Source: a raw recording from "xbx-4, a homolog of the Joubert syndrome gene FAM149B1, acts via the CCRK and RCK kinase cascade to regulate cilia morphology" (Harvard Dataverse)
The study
The authors film GFP-tagged XBX-4, the homolog of the Joubert syndrome protein FAM149B1, in sensory cilia of live wild-type and dyf-18 mutant worms, and make kymographs to measure particle velocities. DYF-18 is the worm's CCRK kinase.

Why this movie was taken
It is one of many recordings of amphid, phasmid and AWA cilia. All were deposited, including those filed as not moving or discarded, so movement should not be assumed. This one shows the head of a dyf-18 mutant, imaged at the amphid cilia. Grey is XBX-4::GFP, expressed from the xbx-4 promoter (promoter and tag order inferred from the file name); dendrites and tissue autofluorescence may also appear. One channel, single plane, 135 frames 0.301 s apart, 0 to 40.3 s; 512 x 512 px, 0.133 µm per pixel (field about 68 µm). No stimulus is recorded; age, immobilisation and body orientation are unknown. Light smoothing, fixed contrast with gamma 0.5; the brightest spots may clip, and there is no bleach correction. The stack was probably motion-aligned: shifting black edges and whole-image jumps or rotations can be artefacts. Structures leaving the focal plane are lost.

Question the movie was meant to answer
Where is XBX-4::GFP in the amphid cilia of a dyf-18 mutant, and does any of it move along them?

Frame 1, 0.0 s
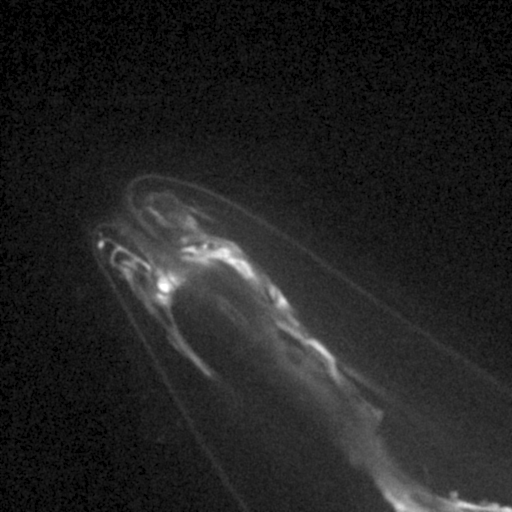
The system is the bundle of sensory cilia at the nose of a dyf-18 mutant worm. Each amphid neuron sends a long dendrite forward, and a cilium grows from its tip toward the nose. Kinesin-2 motors normally carry intraflagellar transport (IFT) trains out along the axonemal microtubules, and dynein brings them back. In other work, loss of the kinase DYF-18 (CCRK) or of DYF-5, the kinase thought to act downstream of it, disturbs IFT and cilium length and shape. The movie asks where XBX-4::GFP resides without DYF-18, and whether it travels along the cilia.

At the start, the neurons hold XBX-4 unevenly. One amphid bundle, probably the nearer in focus, carries strong signal in its anterior strands, likely cilia and their bases, and in thinner tracts behind them that are probably dendrites. Across the head, a bright knot joins a tapering posterior process, perhaps the other amphid or a neighbouring sensory ending. Ahead of it, fine filaments loop back near the lip, ending close to a bright spot. These could be misshapen or elongated cilia, but normally curved endings or overlapping neurons would look similar. XBX-4 therefore apparently reaches ciliary regions without DYF-18, although no second marker separates axoneme from base. A single frame cannot distinguish moving trains from static accumulations.

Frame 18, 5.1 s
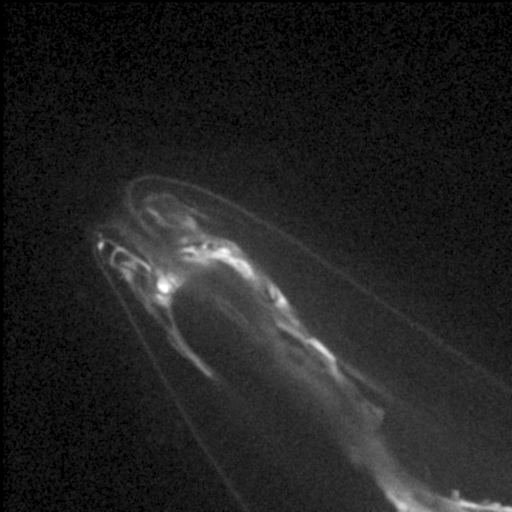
The dyf-18 neurons keep the bulk of their XBX-4 in place over these five seconds. The bright knot, the looped filaments ahead of it, the spot near the lip and the patches along the opposite bundle all keep their positions and relative brightness, and no particle can be followed along a filament. In other work, IFT trains in amphid cilia move at roughly 0.7 to 1.3 µm/s [PMC3112216], so a train could cover several micrometres in this time. The persistent patches are therefore not trains travelling together at that speed; they more likely reflect retained or slowly exchanging protein, or overlapping cilia and dendrites. Faint or rapidly exchanging particles could still pass unseen against this signal.

The loops also hold their shape, so they are stable structures rather than bending filaments. The posterior process behind the knot neither dims nor lengthens measurably, so XBX-4 is not visibly filling or leaving this probable dendrite.

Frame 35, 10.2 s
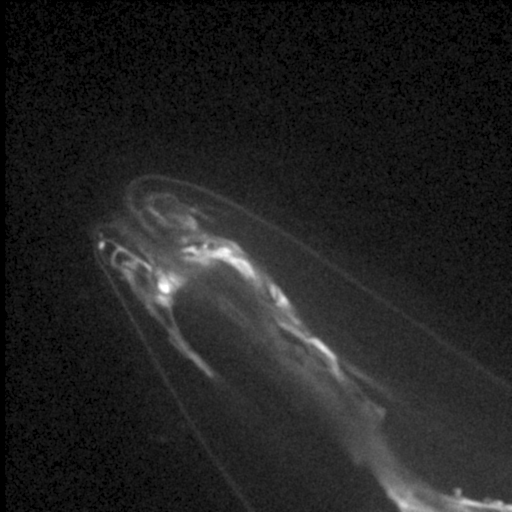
The dyf-18 neurons still hold XBX-4 in the same stable pattern. The bright knot, the looped filaments, the spot near the lip and the patches along the opposite bundle keep their places, and no particle can be followed outward or back. Ten seconds is about the time an IFT train would need, at speeds reported in other work, to run the length of an amphid cilium, typically some 7 to 8 µm. The pattern has therefore outlasted roughly one transit, which strengthens the case for a retained or steadily replenished pool, though it does not show that IFT has stopped: small trains could pass through without altering it.

The faint curved strands in the lip and the dark gap within the bundle's middle patch are also unchanged. The head itself has hardly moved, by about 0.2° and 0.1 µm, which makes this a good stretch for seeing transport: a particle adding about a tenth to the brightness of the front filament or the anterior bundle should have stood out, and none did.

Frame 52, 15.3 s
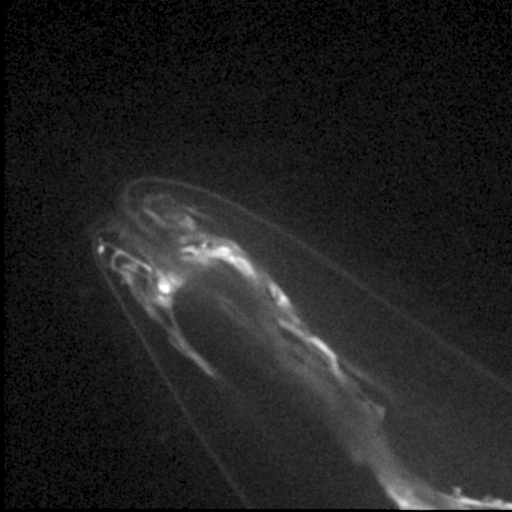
The dyf-18 neurons keep their XBX-4 where it was, now through about 15 s, or one and a half to two transits at the IFT speeds cited earlier. The knot, the spot near the lip and the patches along the opposite bundle persist without spreading or draining along the filaments. Whatever holds this pool, for instance slow exchange at ciliary bases or within swollen cilia, is therefore in near balance over this period. Movement in and out could be equal, so the stability doesn't separate anchored protein from protein that is being replaced.

What moves is the worm's nose. It swings sideways, toward the side with the loops, turning the head by about 1° and carrying the spot near the lip some 0.5 µm while the knot shifts by less than 0.1 µm. The whole lip travels together, so this is probably a small muscle-driven head movement. The lip strands look straighter, the loop slightly narrower and the bundle's gap a little shallower as their tissue turns, which fits passive displacement better than cilia remodelling.

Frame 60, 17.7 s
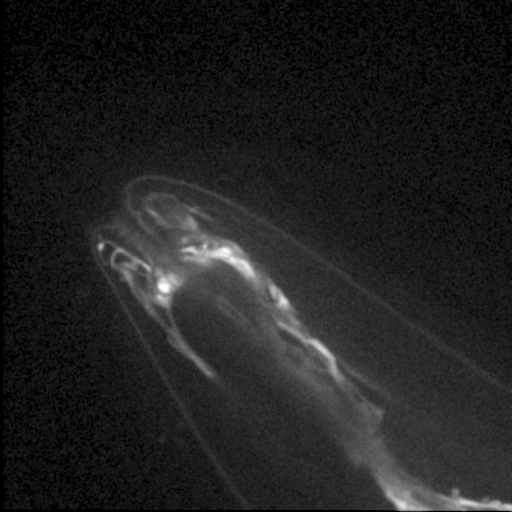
The dyf-18 neurons keep XBX-4 in the same places over these 2.4 s. The knot, the spot near the lip, the loops and the patches along the opposite bundle keep their places in the tissue, and the posterior process neither fills nor drains. At the IFT speeds cited earlier, a train would have covered about 1.7 to 3 µm, far enough to separate it from its starting patch, yet no bright particle advances along any strand. Trains carrying little XBX-4 could still be hidden by the retained pool.

The nose swings back by about 1°, returning the spot near the lip roughly 0.4 µm toward its original place. Two faint features return with it: the strands in the lip look ring-like again, and the dark gap in the opposite bundle's middle patch deepens to a narrow slit with signal on both sides. The gap is therefore probably a space between neighbouring strands, or a swollen one with a dim interior. Changes that reverse with the head's swing fit its turning better than cilia remodelling or XBX-4 leaving the patch.

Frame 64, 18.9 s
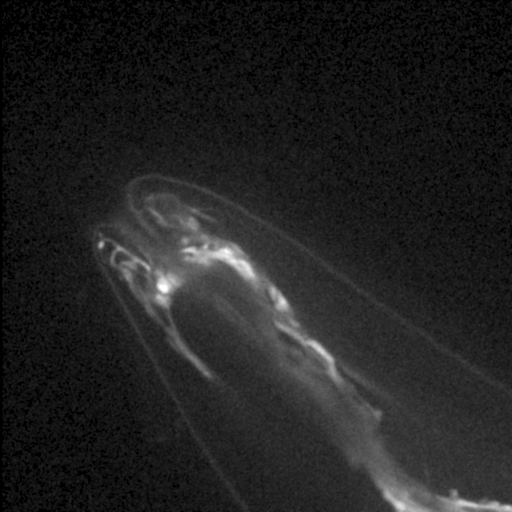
The dyf-18 neurons show no visible redistribution of XBX-4 over this 1.2 s. The knot, the looped filaments, the spot near the lip and the patches along the opposite bundle hold their places in the tissue. At the IFT speeds cited earlier, a train would advance only about 0.2 to 0.4 µm between successive images, and 0.8 to 1.6 µm in all. A bright train should therefore be traceable here without being confused with its neighbours, yet none moves in either direction. This makes undersampling an unlikely reason for missing bright trains, but dim ones could still be lost against the retained pool.

The nose keeps swinging in the same direction, by nearly 1°, and carries the spot near the lip another 0.25 µm back to where it began. The slit in the opposite bundle's middle patch stays recognisable throughout, which supports a persistent gap between strands or a dim interior, rather than a pocket being emptied of XBX-4.

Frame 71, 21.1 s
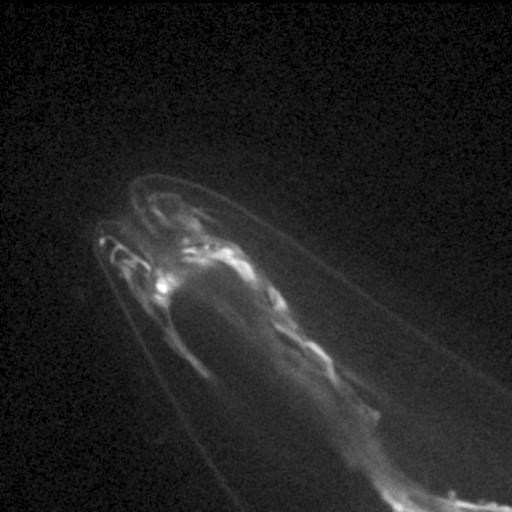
The dyf-18 neurons still keep XBX-4 in the same compartments, and over these 2.2 s nothing advances or returns along a strand. The knot, the looped filaments, the patches along the opposite bundle and the posterior process all persist. By now the pattern has outlasted at least two one-way transits at the IFT speeds cited earlier, so bulk XBX-4 is not being cleared or delivered in visible waves. That fits a retained pool or balanced exchange, and still cannot exclude dim trains.

The nose passes its starting position and bends toward the opposite bundle's side, turning the head by about 1° and moving the spot near the lip some 0.5 µm. The spot dims by about a sixth as it moves, and the ring-like strands and lip contours sharpen. A nose that also tilts slightly through focus would explain these together. The spot's dimming is therefore weak evidence for XBX-4 leaving a ciliary tip, particularly as no signal appears in the adjoining filament.

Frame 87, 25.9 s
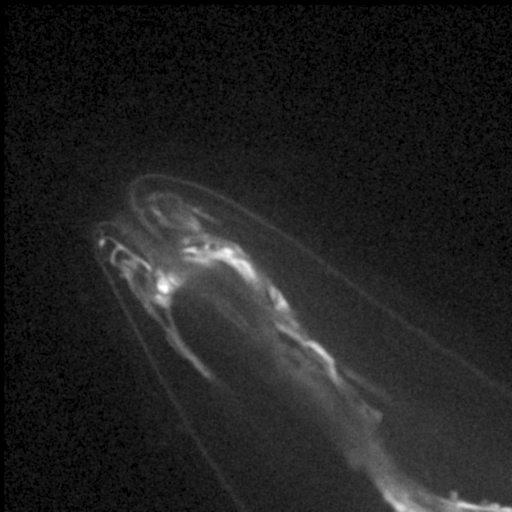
The dyf-18 neurons continue to hold XBX-4 in the same compartments. Over these 4.8 s, a train at the IFT speeds cited earlier would travel about 3.4 to 6.2 µm, most of an amphid cilium's length, yet no bright particle moves along the loops or the opposite bundle. The spot near the lip also persists at close to the same brightness, so its earlier weakening was not the start of XBX-4 draining from that ending.

The knot keeps the lobes it has had from the start, a bright core with dimmer neighbours on either side. It is therefore probably a cluster of adjacent ciliary bases or swollen endings rather than one body, though no marker confirms this. The nose reaches the end of its swing toward the opposite bundle and starts back. The posterior process shows a faint extension beyond its bright end, and the thin tract behind the opposite bundle is slightly clearer farther back. No pulse travels into either, so both probably come better into focus, rather than growing or filling with XBX-4.

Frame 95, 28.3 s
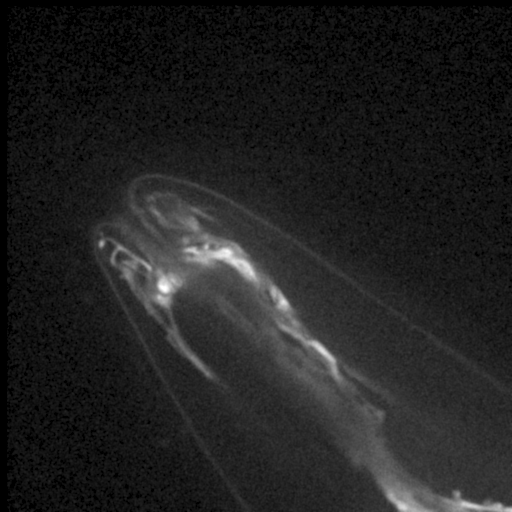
The dyf-18 neurons show no visible redistribution of XBX-4 over these 2.4 s. The knot and its dimmer neighbour, the looped filaments, the spot near the lip and the opposite bundle's patches and slit all persist, and no bright particle leaves them in either direction. This adds another short window in which a bright IFT train should have moved clear of its starting patch, but equal entry and exit or dim trains remain possible. Slow gain or loss could also be missed, because the display compresses brightness differences and the brightest spots may clip.

Just behind the knot, two thin strands converge into the posterior process. The process is therefore probably a bundle of neighbouring dendrites rather than one neurite, though overlap in projection could look the same. Its faint rear extension remains without lengthening steadily, which supports the earlier focus explanation over growth. The lip strands soften slightly and the midline streak shifts a little, again fitting slight head movement.

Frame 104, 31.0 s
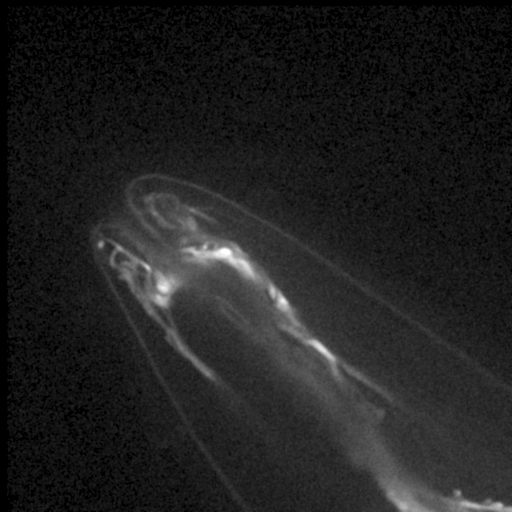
The dyf-18 neurons keep XBX-4 in the same compartments over these 2.7 s, and no bright particle moves along the loops, the opposite bundle or either posterior tract. In the last second, however, the view of all these structures changes at once. The knot's core loses about a fifth of its brightness while its lower neighbour does not, the anterior patch of the opposite bundle brightens, and the strand bending inward at the bundle's rear dims. No transport at IFT speeds could change sites more than 20 µm apart together in under a second, and no pulse enters the adjoining strands, so the focal plane has probably shifted. The nose's slow sideways swing continues smoothly through the change, so refocusing of the microscope is at least as likely as a twitch of the head.

The thin tract behind the opposite bundle now appears as a straight strand continuing rearward, while the brighter strand bends away from it. They are therefore probably two neighbouring dendrites that meet or overlap in projection. The lip strands look more ring-like, and the midline streak resolves into two faint parallel edges, probably the pharyngeal lining. These structures sharpen as the knot softens, as expected if they lie at different depths.

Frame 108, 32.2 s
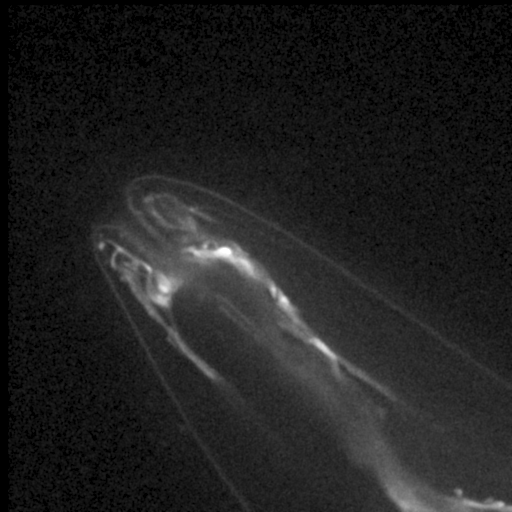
The dyf-18 neurons again keep XBX-4 in place. Over these 1.2 s a train at the IFT speeds cited earlier would advance about 0.8 to 1.6 µm, yet no bright particle separates from the knot, the loops or the opposite bundle's patches. This is another short window against bright trains, but not against dim ones or balanced exchange.

The change of focal plane completes and holds. The knot's core loses a further tenth of its brightness instead of recovering, while its lower neighbour stays as it was. Both posterior tracts can be followed slightly farther back, as faint continuations beyond their bright ends. They brighten without a pulse travelling along them, and the midline streak lengthens too, so more of each dendrite now probably lies in focus. The opposite bundle's middle patch resolves into two bright spots on either side of its slit, which fits neighbouring strands seen at a new depth. At the anterior end of the opposite bundle, a tiny loop beside the brightest patch keeps its shape throughout. It is probably a curled ciliary ending or crossing strands, and it shows no sign of remodelling.

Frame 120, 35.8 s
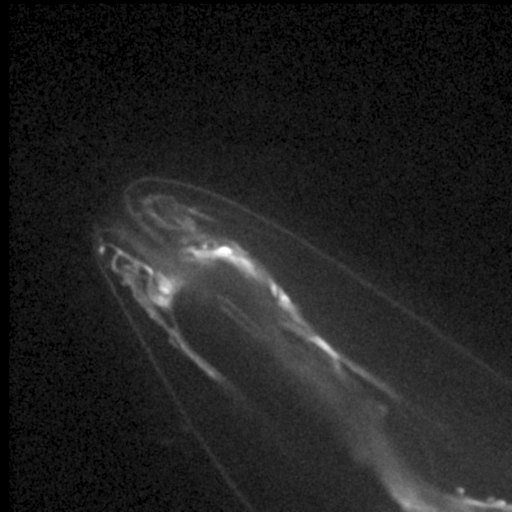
The dyf-18 neurons still keep XBX-4 in the same compartments. In these 3.6 s, a train at the IFT speeds cited earlier would cover about 2.5 to 4.7 µm, around half an amphid cilium or more, yet no bright particle leaves the knot, the loops or the opposite bundle's patches, and none enters the posterior tracts. The pattern has now lasted at least three one-way transits, so the visible pool is retained or replenished about as fast as it leaves; dim trains remain possible.

The nose swings again toward the side with the loops, by more than 1°, moving the spot near the lip by about half a micrometre. The spot does not lose brightness on the way, so nothing suggests XBX-4 leaving that ending. The knot's core dims only a little more, the posterior process keeps its longer visible reach, and the midline streak still shows two parallel edges. The neurons therefore appear to be seen in the new plane they entered near 31 s. A stable new view, without further growth of either tract, argues against dendrites extending or filling with XBX-4.

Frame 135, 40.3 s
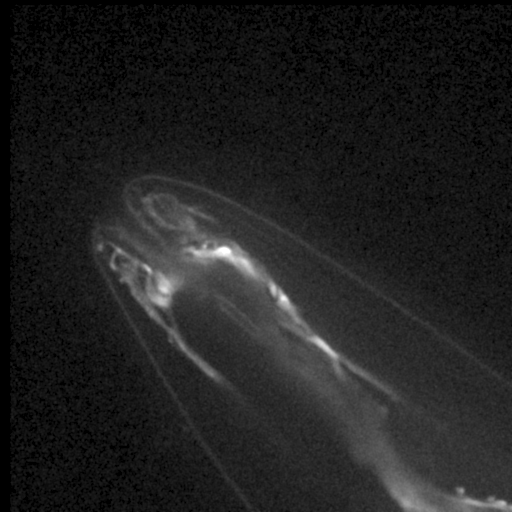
The dyf-18 neurons end the recording with XBX-4 still in the same compartments. During these 4.5 s a train at the IFT speeds cited earlier would cover about 3.1 to 5.9 µm, yet no bright particle advances or returns along the loops or the opposite bundle. The spot near the lip fades by nearly half and the knot's core dims slightly further, but no signal moves into the adjoining filaments. The nose is swinging back at the same time, so the spot has probably turned out of focus. Bleaching is too slow to explain it, because the whole head lost only about 4% in the first 30 s.

Over 40 s, at least three and a half one-way transits, XBX-4 thus persists in probable cilia, their bases and dendrites without visible processive movement. A retained pool or balanced exchange would explain this. Trains much dimmer than the strands they travel on could still be hidden, and the lack of visible movement in this one animal cannot by itself be attributed to loss of DYF-18.

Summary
Amphid neurons in the worm's nose extend cilia from their dendrite tips. IFT motors normally carry cargo along these cilia, and in other work loss of DYF-18 elongates them [PMC9391949]. In this mutant, XBX-4 already filled distinct sites at 0.0 s: a lobed knot of probable ciliary bases or swollen endings, looped filaments and a spot near the lip, patches along the opposite bundle, and thinner tracts behind, probably dendrites.

The neurons kept this pattern to 40.3 s, and no bright particle travelled along a strand. Two other things changed. The nose swung slowly from side to side, turning the head by 1.5 to 2° each way and moving the lip spot by up to about half a micrometre or slightly more: toward the loops by 15 s, toward the opposite bundle by about 22 s, and toward the loops again by 36 s. Near 31 s the focal plane shifted within about a second and stayed shifted: the knot's core dimmed, the opposite bundle's anterior patch brightened, and both posterior tracts became visible farther back. Sites over 20 µm apart changed together with no pulse between them, so this was not transport. The pool outlasted at least three and a half one-way transits at published IFT speeds [PMC3112216], which fits retention or balanced exchange.

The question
The movie answers partly. XBX-4 is in probable amphid cilia and their bases, and also in tracts behind them that are probably dendrites; 0.0 s shows the loops and knot best, and 32.2 s the tracts. Without a second marker, cilium, base and dendrite cannot be separated with confidence.

I saw no particle move along a strand in either direction. In the steadiest stretch, 0 to 12 s, a particle adding about a tenth to the brightness of the front filament or the bundle would have been recognisable. After the focal shift, one adding about a fifth would have been recognisable on the front filament and the strand behind the loops. Dimmer trains or rapid exchange could be hidden. One wild-type recording examined the same way over 12 s also showed no clear moving particle, so the absence of visible movement cannot be attributed to losing DYF-18.

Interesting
1. Filaments near the lip loop back, clearest at 0.0 and 21.1 s, and the loops persist. Cilia may overgrow or curl without DYF-18, as elongated cilia in other work would suggest. Other dyf-18 recordings also show curled endings near the lip; two wild-type ones show curved or forked endings but no closed loop. Confidence is low to moderate, because so few animals were compared and overlapping endings look similar. Three-dimensional imaging with an axoneme marker, in mutant, wild-type and rescued worms, would test this.

2. The opposite bundle carries strong signal for roughly 25 µm, several times a typical 7–8 µm amphid cilium. XBX-4 therefore probably occupies dendrites too. In two wild-type recordings the signal also runs back for more than 40 µm, so dendritic XBX-4 is not peculiar to the mutant. The slit in the middle patch (18.9 s) may be a gap between strands or a swelling. Transition-zone and dendrite-membrane markers would help.

3. The knot is lobed from the start, and its core dims while its lower neighbour does not when focus shifts near 31 s. It is probably several bases at different depths, which could hold a retained XBX-4 pool. Confidence is moderate for a cluster, low for retention. FRAP with z-stacks would separate anchoring, exchange and refocusing.

